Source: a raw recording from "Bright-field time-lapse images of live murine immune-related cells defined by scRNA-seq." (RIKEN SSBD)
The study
The depositors filmed single live mouse cells, then isolated them with an automated cell picker and assigned each cell's type by single-cell RNA sequencing. One set covers three cell lines (T cell, leukemia, hematopoietic progenitor), the other primary blood mononuclear cells.

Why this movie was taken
It is one of many recordings linking label-free images to sequencing-defined cell types, and was not chosen for a particular event. It shows one cell of the leukemia line; the three lines were apparently imaged as a mixture (inferred from the file name). Greyscale transmitted light, Nikon Ti2-E inverted microscope, 20x objective, one focal plane. There is no fluorescent marker; brightness is optical contrast and depends on focus. 30 frames, 1 min apart, 0 to 29 min. The field is a 32 x 32 µm crop, enlarged fourfold to 400 x 400 px (0.08 µm per pixel), with fixed contrast and no frames dropped or averaged. The crop appears to be re-centred on the cell in each frame (inferred), so travel across the dish cannot be measured. No treatment, stimulus or control is recorded; medium, temperature and substrate are unknown.

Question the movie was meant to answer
What do the shape, outline and internal texture of this cell look like in bright field, and do they change over 29 min?

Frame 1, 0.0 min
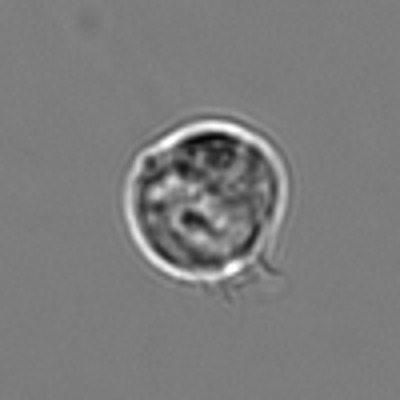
This is a single mouse leukemia cell, a blood-lineage cell that probably grows in suspension or only loosely attached. In such cells an actomyosin cortex under the membrane pulls the body toward a sphere, while local actin assembly or weakening of the cortex pushes out protrusions or blebs. A large nucleus typically fills most of the interior, with mitochondria, vesicles and granules packed into the remaining cytoplasm. The recording asks how much outline and internal texture change over half an hour without any recorded stimulus, in a cell later identified by its RNA.

At the start the cell is compact and nearly round, about 13 µm across, with an unbroken, sharply refracting edge that suggests an intact membrane. It is not symmetric, though. One flank carries a low shoulder, and the opposite side extends several fine processes a few micrometres long, next to a faint, thin fold of the margin. These could be filopodia, a small ruffle, or retraction fibres left where the cell held the substrate; whether they grow or shorten should help decide. The interior is coarsely textured. The dark elongated body near the centre may be a nucleolus or a nuclear fold, but the nuclear boundary cannot be traced without a label.

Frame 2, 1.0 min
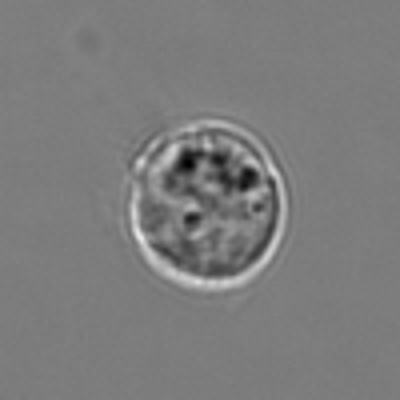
The cell has pulled in or lost the contact of its fine processes within one minute and now has a nearly circular outline, as expected if cortical tension dominates that margin. Loss this fast fits filopodia, a small ruffle or released retraction fibres; a roll of the cell or a focus shift could also hide them, so their nature stays open.

On the opposite side, the earlier shoulder has given way to a broad, shallow cap between two notches in the outline. A thin, granule-poor rim separates its membrane from the textured interior. This could be a low bleb, where membrane lifts off the cortex and cytosol fills the gap, or an actin-rich lamella that excludes organelles; rounding up again within minutes would favour a bleb.

Dark granules or vesicles now cluster beneath the cap. The central elongated body now appears as a compact round spot, which weakens the nuclear-fold reading, though rotation could show it end-on.

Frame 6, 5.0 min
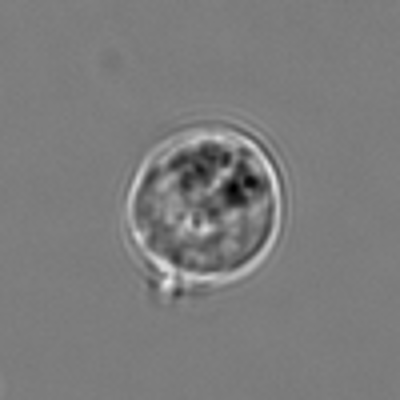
The cell keeps breaking its rounded shape at one site after another, so its cortex is active rather than settled. By 2 min the shallow cap has been drawn in on one side and survives on the other only as a rim about 1 µm wide, while a smooth, organelle-poor cone projects from the pole opposite the granule cluster. By 3 min that cone has been withdrawn and a textured peak rises on the granule side. The cell is nearly round again at 4 min, with a thin crescent along one flank, and by 5 min a knob under 3 µm long protrudes near there.

Local cortical weakening driven by internal pressure, or bursts of actin assembly, could both turn over this fast. Blebs in other cells grow in 10-30 s and retract in 1-2 min (PMC4632591), so the cap's staged withdrawal is compatible with a bleb but does not exclude a lamella. The cone's straight sides are less bleb-like, and one-minute sampling misses the growth phase.

The granules stay on one side throughout, which argues against large rolls and suggests that internal polarity persists while protrusion sites change. The compact central spot fades and sharpens between frames, probably with focus, so its changing form does not identify it.

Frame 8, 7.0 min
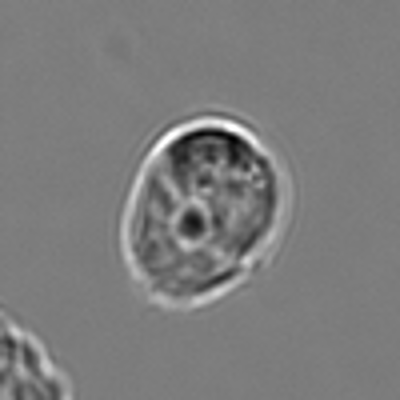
The cell lengthens from roughly 12 µm to about 15-16 µm along the axis from the granule pole to the opposite pole, so protrusion now outweighs the cortex's tendency to round it. At 6 min, a smooth, organelle-free margin flanks both sides, and two fine processes about 2-4 µm long extend from the pole opposite the granules, near the earlier knob. Thin sheets with fine processes fit actin-driven ruffling better than blebbing alone, although retraction fibres remain possible. By 7 min the processes are gone and a broad, notched lobe occupies that pole, so this end is repeatedly remodelled. The lobe itself could be a bleb or a folded lamella.

The granule-rich region stays at its own pole, supporting a persistent polarity. The central body is now a ringed disc about 2.5 µm across; a nucleolus or a vacuole could look like this, and focus strongly affects its size.

A neighbouring cell reaches the field at 6 min and its edge advances about 5 µm by 7 min. Over that minute this cell shifts only about 1 µm against a faint mark in the background, so the neighbour probably did most of the moving, if that mark is stationary. They do not touch.

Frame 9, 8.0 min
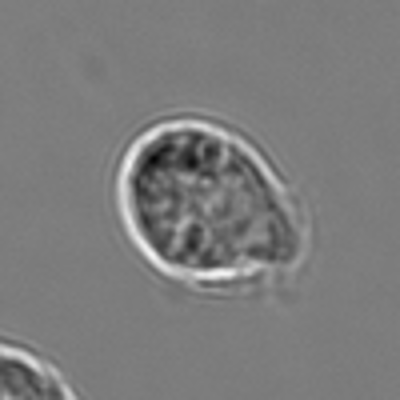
The cell has reshaped from a blunt oval into a teardrop about 16 µm long and 12 µm wide, by drawing in one protrusion while extending a tapered corner beside it. The broad lobe of 7 min is gone, replaced by a smooth, taut margin, so it lasted only a minute or two. A faint veil almost free of organelles now fringes the corner, and another thin sheet with fine streaks lies along the adjoining margin. Such thin, streaked sheets favour an actin-based ruffle or lamella here over a rounded bleb, though retraction fibres could also give the streaks.

The darkest granules still lie mostly away from the protruding corner. Local actin growth there with cortical contraction elsewhere would produce this front-to-rear arrangement, but one frame does not establish directed crawling.

The ringed disc is no longer recognisable; a narrow dark body lies nearer the smooth margin. Since texture changes throughout the cell, a tilt or focus change is likelier than the disc's disappearance.

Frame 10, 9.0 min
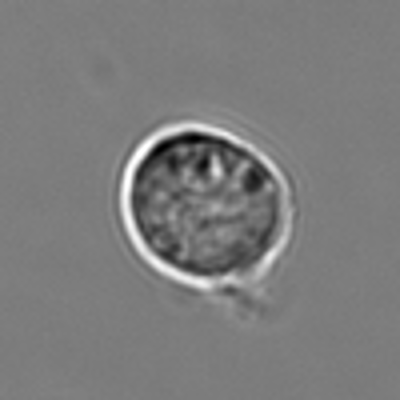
The cell has pulled its tapered corner back into the body within a minute, returning from a 16 µm teardrop to a nearly round shape about 13 µm across. Cortical contraction, or loss of the actin network supporting the corner, would do this. The corner's short life weakens the idea that it was a stable leading edge.

Rounding is incomplete at that pole. A thin, ragged process about 4 µm long still projects there, and a smooth, organelle-poor rim lies along the adjoining flank. The process could be the collapsed remains of the streaked sheet, a retraction fibre still holding the substrate, or a new ruffle. The same pole has been remodelled since 6 min, so protrusive activity or adhesion probably remains concentrated there.

The darkest granules stay on the far side, but a dark round body about 2 µm across now lies beneath the flank between the poles. It may be a vesicle or granule cluster; with one focal plane, tilt or focus could have revealed it.

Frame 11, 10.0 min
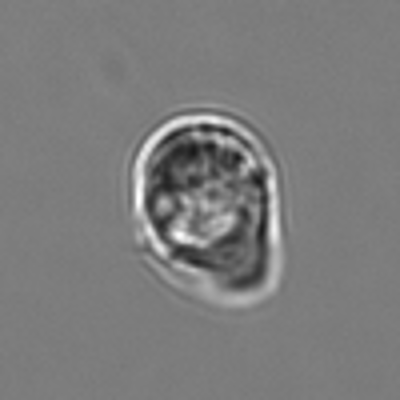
The cell pushes a broad, blunt lobe out of the pole that held the ragged process a minute ago, going from nearly round to about 15-16 µm long. Its body narrows to roughly 11-12 µm, so cytoplasm has probably been squeezed toward this pole rather than added. The lobe holds smooth, granule-poor cytoplasm, while the dark granules stay at the opposite end, as before. Cortical contraction around the body driving cytosol into a weaker pole would give this shape, as would actin assembly that excludes organelles.

A thin, faint sheet also fringes one flank, across the cell from the flank that carried the smooth rim and the dark round body at 9 min. This favours an actin-based lamella there, so both mechanisms may act together. The ragged process is no longer visible; it was either withdrawn or absorbed into the lobe, which makes a lasting tether less likely. Repeated protrusion here since 6 min supports a preferred, though unstable, front.

A bright, curved band now separates the textured interior from the lobe. It could be the nuclear edge or the limit of packed organelles, but tilt or focus also affects its contrast.

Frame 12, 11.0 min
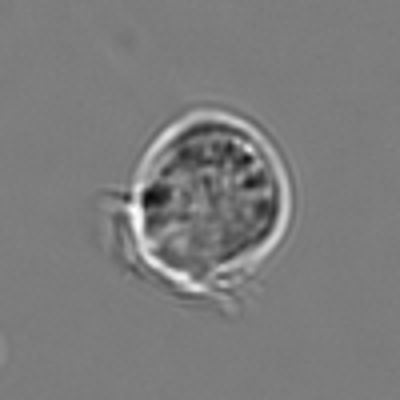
The cell has drawn its broad lobe back within a minute and is again nearly round, about 13 µm across, with only a short point left at that pole. Cortical contraction, perhaps with actin reassembling under the lobe's membrane, would return the cytoplasm to the body this fast. The same pole was also rounded at 9 min, so the cell extends and retracts there repeatedly without keeping a front.

Thin structures outlast or replace the lobe. Fine processes about 3 µm long project from the point and from the flank that was fringed at 10 min, with a faint, streaked sheet between them. Those at the point could be retraction fibres left by the lobe. The flank process stands where no lobe was, which favours a ruffle or filopodium there.

A dark body about 2 µm across lies beneath the flank process. It is not the body seen at 9 min: that one lay under the opposite flank, where a dark spot still keeps almost the same place. A bright spot lay near the new body's position at 10 min, so a vesicle or granule cluster there may be changing contrast with focus. The bright internal band is gone, which weakens its reading as a stable nuclear edge.

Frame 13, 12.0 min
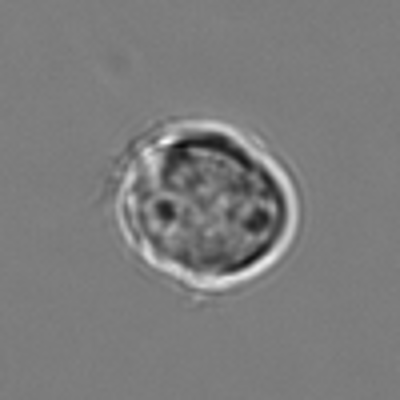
The cell has moved its protrusive activity from the pole that made the lobes to the adjoining flank. The point and its processes have almost gone, leaving a blunt margin and a tiny remnant, while the flank swells into a low, smooth-edged bulge. The cell is now about 14 µm wide across this flank, up from about 12.5 µm, and shorter along its former long axis, so it has probably redistributed cytoplasm. A shallow bleb or a spreading lamella could form the bulge; the faint streaks just outside it favour some actin-based ruffling.

The round body under this flank, still about 2 µm across, now lies nearly 4 µm from the membrane instead of under 2 µm, consistent with the margin advancing past it. This supports a discrete vesicle or granule cluster.

At the former granule pole, a dark, texture-poor crescent replaces the scattered granules, and another dark body appears to one side. Organelles may have drawn inward there, but tilt or focus could do the same, so the internal polarity is less certain than earlier notes suggested.

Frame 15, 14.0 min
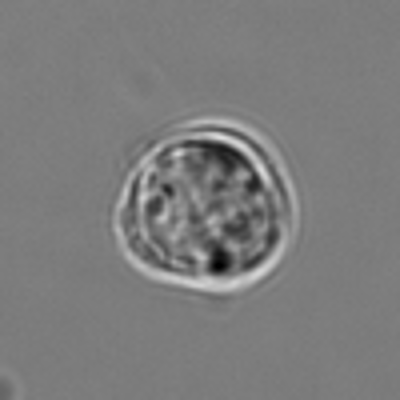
The cell briefly roughens its active flank and then smooths it, ending with organelle-poor rims on two sides at once. At 13 min a row of short processes, about 2 µm long, fringes the flank that bulged at 12 min, beside a faint veil. Such a fringe fits actin ruffles or filopodia, or membrane wrinkled as the bulge collapsed.

By 14 min the fringe is gone. A smooth outer edge stands 1-2 µm outside a sharp inner contour, both along this flank and around the former granule pole. Blebs lifting off the cortex, or thin lamellae spreading around the body, could exclude organelles this way. The inner line might be old cortex or the edge of packed organelles, though a tilted cell could show a second contour. Activity on opposite sides weakens the earlier idea of a preferred front.

The dark bodies are rearranged, with a very dark one now near the former lobe pole. One-minute sampling cannot link it reliably to the earlier flank body.

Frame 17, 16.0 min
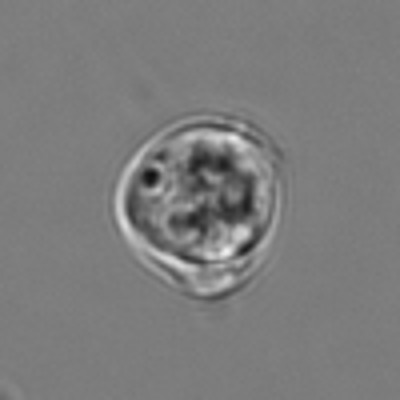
The cell retracts both organelle-poor rims within a minute, then protrudes again at its former lobe pole. At 15 min the double contour is gone and the body is about 13 µm across. Splayed processes up to about 4 µm long remain off the active flank, where one rim had stood. Retraction fibres left by a withdrawn lamella fit this best, though filopodia are possible; either reading favours a thin sheet over a simple bleb there. They are no longer seen at 16 min.

By then a tapered, granule-poor cap projects nearly 3 µm from the lobe pole, outside a smooth inner contour, and a thin rim fringes the former granule pole. Actin assembly or a bleb could form the cap. The lobe pole's activity had therefore paused, not moved away for good.

At 15 min one dark round body lies under the flank and another near the lobe pole, so these are separate. Only the flank body stays distinct at 16 min, supporting a discrete vesicle or granule. The coarse dark patches now in the interior could be chromatin or organelles brought into focus.

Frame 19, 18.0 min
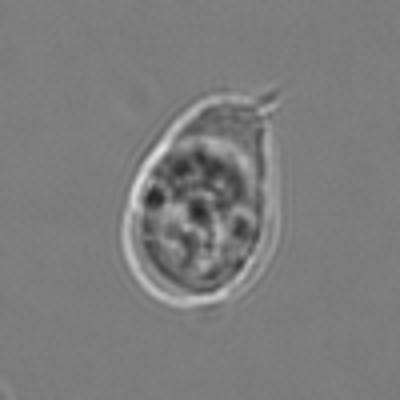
The cell has reversed its protrusive axis: it withdraws the cap at the former lobe pole, then builds a larger lobe at the former granule pole. At 17 min the body is nearly round, about 13 µm across, with a thin rim along the active flank. Faint streaks and processes about 3 µm long fan out from the granule pole. By 18 min a broad, granule-poor lobe occupies that end, making the cell about 17 µm long, and a process about 2 µm long persists at its corner.

The fan preceding the lobe favours actin assembly there, probably helped by contraction pushing cytosol forward. A bleb remains possible, and the corner process could be a filopodium or an adhesion remnant.

The dark flank body stays on its side, arguing against a large roll, so the earlier "front" was not a fixed polarity. A bright curved band again borders the textured interior, as beside the 10 min lobe. Its return supports a real edge of nucleus or packed organelles.

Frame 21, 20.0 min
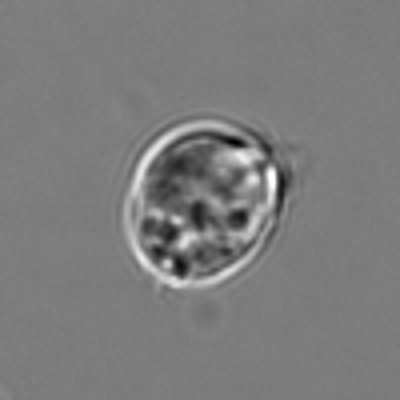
The cell now makes protrusions at both poles at once, then withdraws nearly all of them within a minute. At 19 min the lobe at the former granule pole persists as a narrower, smoother cap, so it outlasts most earlier protrusions. The opposite pole puts out a ragged fold, fine processes and a faint sheet a few micrometres wide. These thin structures suggest actin ruffling, although a withdrawing margin could wrinkle in the same way.

By 20 min the cell is nearly round, about 13 µm across, with a tiny process at the ragged pole. Renewed cortical contraction, or disassembly of protrusive actin, would reverse both ends this fast. A strongly refracting edge beside the former lobe may be folded membrane or thickened cortex, though tilt could heighten it.

The bright internal band lasted with the lobe and is now gone, favouring an organelle–cytosol boundary over a fixed nuclear edge. Dark granules or vesicles now cluster near the formerly ragged pole; cytoplasmic flow, tilt or focus could explain this.

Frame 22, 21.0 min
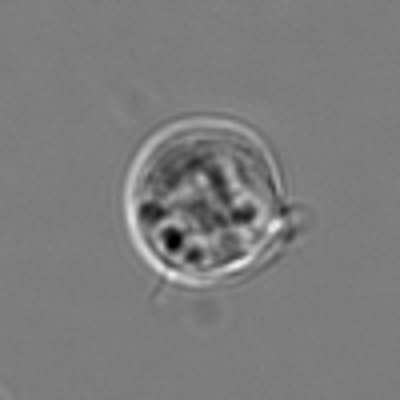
The cell completes its rounding and confines protrusion to two small sites. Cortical tension has smoothed the former granule pole into an even arc, and the body stays about 13 µm across. The strongly refracting edge there has given way to a pinched knob about 2 µm long, a few micrometres along the margin on a second flank, across the cell from the one that bulged and rimmed between 12 and 17 min. The old fold probably gathered into this knob as the membrane tightened, but a small new bleb is also possible. A faint, thin sheet along the margin beside the knob suggests some actin-based lamella remains, so protrusion has changed sides.

At the opposite pole, the fine process now reaches about 2 µm instead of 1 µm, while the margin at its base hardly moves. That favours a growing filopodium over a retraction fibre, unless focus has simply revealed more of it.

The dark bodies near this pole persist as discrete, rounded spots, supporting vesicles or granules. A separate round body beneath the second flank also keeps its place from 20 min; it is not the body followed under the first flank up to 18 min. The opposite half stays granule-poor and could hold the nucleus, though no boundary confirms it.

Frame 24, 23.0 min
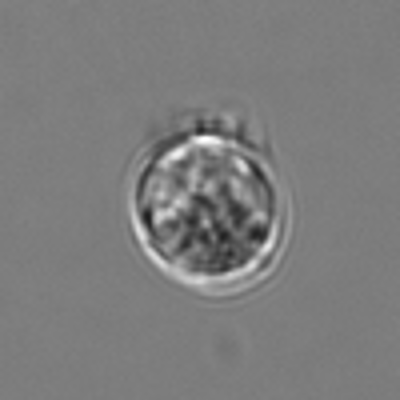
The cell throws out and withdraws another lobe within two minutes, then ruffles near the opposite end. At 22 min the knob has been drawn in, leaving a frayed margin with processes under 2 µm long close to where the fold stood at 20 min. Meanwhile a smooth, granule-poor lobe about 3 µm long fills the pole where the fine process had stood, lengthening the cell to about 15 µm. The process may have been an early sign of actin activity there, although a bleb could have lifted the same margin.

By 23 min the lobe has been pulled in, and a tight, nearly circular body about 12 µm across remains. Short processes and a faint veil now fringe the side near the former granule pole, where a faint sheet already lay at 22 min. This order favours an actin ruffle, though a withdrawing lamella could also wrinkle this way. A smooth rim about 1 µm wide also lies along the second flank, the one that carried the knob.

The round body beneath that flank stays on its side, arguing against a large roll. The sharp granules near the lobe pole give way to finer, mottled texture, more likely through tilt or focus than loss.

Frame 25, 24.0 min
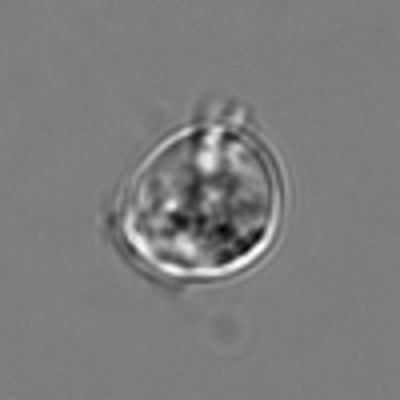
The cell turns its ruffled side, near the former granule pole, into a narrower, tapered end and changes from nearly circular to a rounded triangle about 12-13 µm across. The broad fringe condenses to two short, thick processes about 2 µm long, so protrusion or remaining attachment is now concentrated there. Local actin assembly could draw the margin out this way, but retraction fibres holding it under tension would also straighten the adjoining sides.

The smooth rim along the second flank has been withdrawn, while a faint veil now fringes the margin near the lobe pole, away from that flank. A thin lamella probably spreads there, again near the opposite end, as at 19 min.

Two bright spots line up inward from the tapered end, perhaps vesicles or a membrane fold below the processes. Dark granules form a band about 4 µm long inside the second flank. The round body followed there since 20 min may have joined this cluster, though tilt or focus could make the granules overlap.

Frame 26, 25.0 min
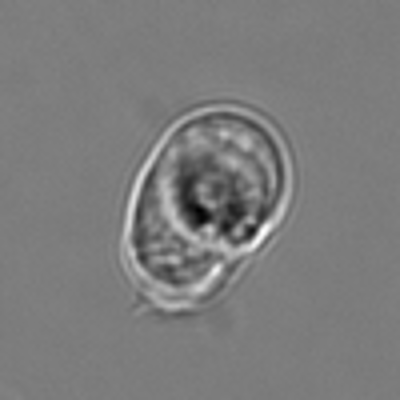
The cell drives cytoplasm into a large lobe at its lobe pole, almost exactly where the 22 min lobe stood, going from a rounded triangle to a body nearly 17 µm long and about 12 µm wide. A veil already fringed that margin at 24 min, and fine processes now stand at the lobe's outer corner, so actin assembly probably helped; cortical contraction could push the contents in the same direction. The processes at the opposite end are gone, leaving a smooth arc.

A sharp notch on the second flank marks the lobe's base. Locally contracted cortex or a membrane fold could make it; with no matching notch opposite, it gives little reason to suspect division.

Unlike earlier granule-poor lobes, this one holds finely textured cytoplasm, so small organelles probably entered, which is less like a fresh bleb. The bright curved band returns with texture on both sides, so the organelle–cytosol boundary favoured at 20 min now looks less likely than a nuclear edge. Inside it, a ringed body nearly 3 µm across resembles the 7 min disc and may be a nucleolus, although a vacuole or focus remains possible.

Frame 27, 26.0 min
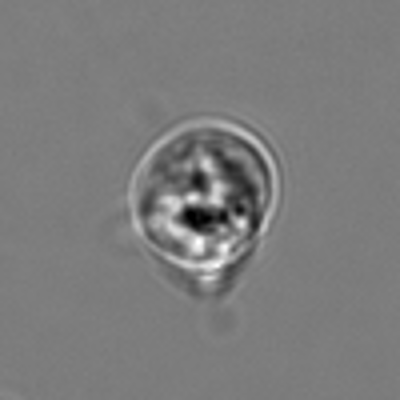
The cell pulls its large lobe back into the body within a minute, shrinking from nearly 17 µm long to a nearly round outline about 12 µm across. Renewed cortical contraction, probably with loss of the lobe's supporting actin, would return cytoplasm this fast. The notch has vanished with the lobe, so it was a transient fold or constriction, not a division furrow.

A faint, organelle-poor cone about 2 µm long remains outside the sharp margin, near the withdrawn lobe and shifted toward the second flank. Its broad base and tapered sides fit a collapsing lamella, perhaps still attached at its tip; a new ruffle is also possible, and its low contrast suggests that it lies outside the focal plane.

Dark material now forms a body about 4 µm long, with a separate granule toward the second flank. Organelles may have been packed together by rounding, but tilt or focus could do this too. The curved band and ringed body are no longer recognisable, so the nuclear-edge and nucleolus readings from 25 min stay unconfirmed.

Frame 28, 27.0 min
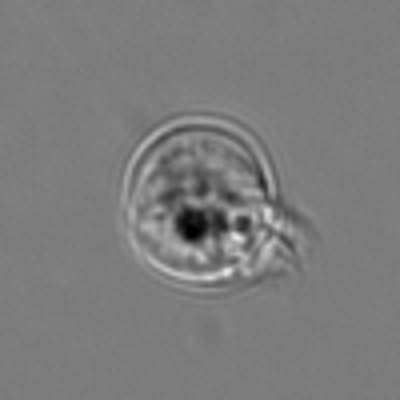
The cell shifts its thin protrusion around the margin onto the second flank, where the knob and notch stood earlier, while its body stays rounded, about 12-13 µm across. The smooth cone of 26 min is gone, and a pleated, streaked sheet now fans out nearly 4 µm from the flank. Its folds and fine ridges favour an actin-based ruffle over a bleb, with local actin assembly probably driving it. The cone may have swept sideways into this sheet or collapsed as a new one formed; one-minute sampling cannot separate these.

A smooth, organelle-poor rim about 1 µm wide also appears around the side away from the ruffle, as at 14 min. It could be a low bleb or thin lamella, although tilt or focus could give a second contour.

The dark material now resolves into a round body nearly 3 µm across and a smaller neighbour, with the granule still beside them toward the flank. This kept order supports discrete bodies, perhaps vesicles or granule clusters, and argues against the whole cell having rotated to move the protrusion.

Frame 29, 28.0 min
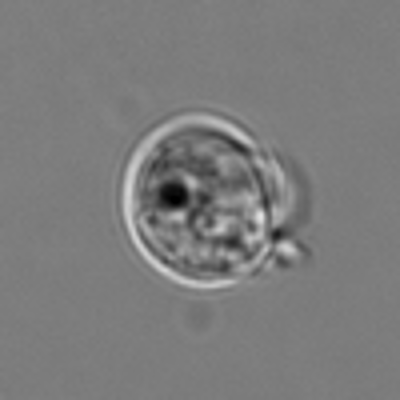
The cell gathers its pleated sheet into a small knob and spreads a new, broader cap along the neighbouring margin, so protrusion keeps moving around the edge while the body stays rounded. The knob, about 3 µm long, stands almost where the sheet fanned out at 27 min and is probably its folded remains, though a small bleb pinched at its base is possible. The cap, also about 3 µm deep, covers a margin that was smooth a minute ago. A sharp inner contour still runs beneath it, as if membrane had lifted off old cortex in a bleb, but faint streaks inside it fit an actin-based lamella at least as well.

The largest dark body remains compact, just over 2 µm across, but lies about 3 µm from its earlier place, farther from the protruding second flank. Its two neighbours can no longer be matched, so the kept order used at 27 min against rotation has not lasted; cytoplasmic flow, a partial roll or tilt could explain this.

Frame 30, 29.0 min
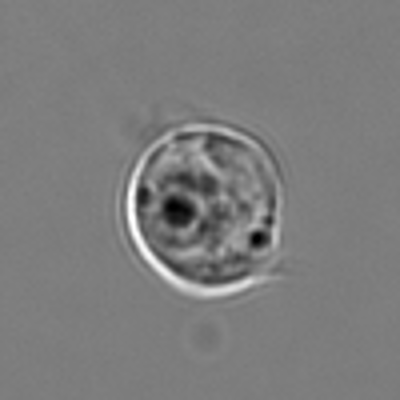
The cell withdraws both its cap and its knob within a minute and ends nearly round, about 13 µm across, so cortical contraction, probably with loss of protrusive actin, again restores the body. The margin under the former cap is slightly flattened. Near the knob's base only a tapered, faint process about 2 µm long remains. It could be a retraction fibre or the collapsed edge of the earlier sheet.

The largest dark body, about 2.5 µm across, hardly moves relative to the cell, which supports a discrete structure and argues against a large roll in this interval. A smaller body and a granule now sit beneath the withdrawn cap, and another granule lies at the opposite margin; inward flow or focus could have brought them into view.

Over 29 min the cell repeatedly departs from and returns to a rounded shape, without a lasting front, visible division or obvious lysis. Bright field cannot apportion this between ruffling and blebbing, or identify the dark bodies.

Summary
This mouse leukemia cell behaves like a pressurised body inside a contractile cortex. Actin assembly or local cortical weakening pushes the margin out, and contraction, probably with loss of protrusive actin, returns it toward a sphere. No molecule was labelled, so these mechanisms are inferred from shape and speed. Blebs in other cells retract in 1-2 min (PMC4632591), so speed alone does not separate blebs from ruffles here.

The cell starts nearly round, about 13 µm across, with fine processes that are gone by 1 min. Small caps, cones and knobs then come and go until 5 min. Larger departures follow: a teardrop about 16 µm long at 8 min, and lobes at 10, 18-19, 22 and 25 min that lengthen it to 15-17 µm. Most vanish within one or two minutes, and the cell is nearly round again at 9, 11, 17, 20-21, 23, 26 and 29 min. Protrusion favours one pole from 6 to 11 min, then one flank from 11 to 15 min, the opposite pole at 17-19 min and the other flank at 27-28 min. The first pole keeps returning, with a cap at 16 min and lobes at 22 and 25 min, so it is a recurrent site but not a lasting front. The cell neither divides nor obviously lyses.

Against faint background marks that keep almost the same spacing, the cell shifts roughly 8 µm in all, toward its original granule pole and away from the pole that lobes most. If the marks are stationary and the stage did not drift, the cell travels slowly and its lobes do not lead the way.

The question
The movie answers the question clearly for outline and partly for texture. The cell is a compact, refractile body, usually 12-13 µm across when rounded, with a granular, mottled interior and changing lobes, sheets and fine processes. The outline changes nearly every minute: compare the ragged process at 9 min, the smooth cap at 16 min, the paired processes at 24 min and the rounded end state at 29 min.

Texture also changes, from coarse at 0 min to finer at 9 min, dark patches at 16 min and discrete dark bodies at 29 min. A single focal plane cannot separate organelle movement from tilt or focus.

These features do not define the line. Of three other recordings of leukemia cells, two stay elongated throughout and one stays rounded with a ruffled side, while a T cell and a progenitor cell from the same set also keep changing outline.

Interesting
1. Thin sheets or processes occupied a margin one minute before it bulged or formed a lobe (9 to 10, 11 to 12, 17 to 18, 21 to 22, 24 to 25 min). By eye that is five of ten larger protrusions, against one or two expected if sites were placed at random. Actin assembly may prime these sites, or weak adhesions may mark them. Confidence is low to moderate: the recurrent pole inflates the match, the 2 and 8 min protrusions had no clear forerunner, and most thin structures led to nothing. Imaging every few seconds with actin and membrane reporters, with and without Arp2/3 inhibition, would test this; since partial loss of Arp2/3 activity makes primary T cells bleb (PMC7028084), a shift from sheets to blebs would be informative too.

2. The cell rounds repeatedly, often within a minute of a large lobe. This could reflect pulsed myosin contraction; rounding is clear, but its cause and any rhythm are not. A myosin reporter, blebbistatin and longer recordings of many cells would test it.

3. A bright curved band accompanies the lobes at 10, 18-19 and 25 min. The nucleus may shift or deform as cytoplasm moves, or packed organelles may form the boundary. Confidence is low; z-stacks with DNA and organelle dyes would distinguish these. They could also identify the dark bodies, some of which may be macropinosomes, since these form where ruffles collide in macrophages (PMC8355319).

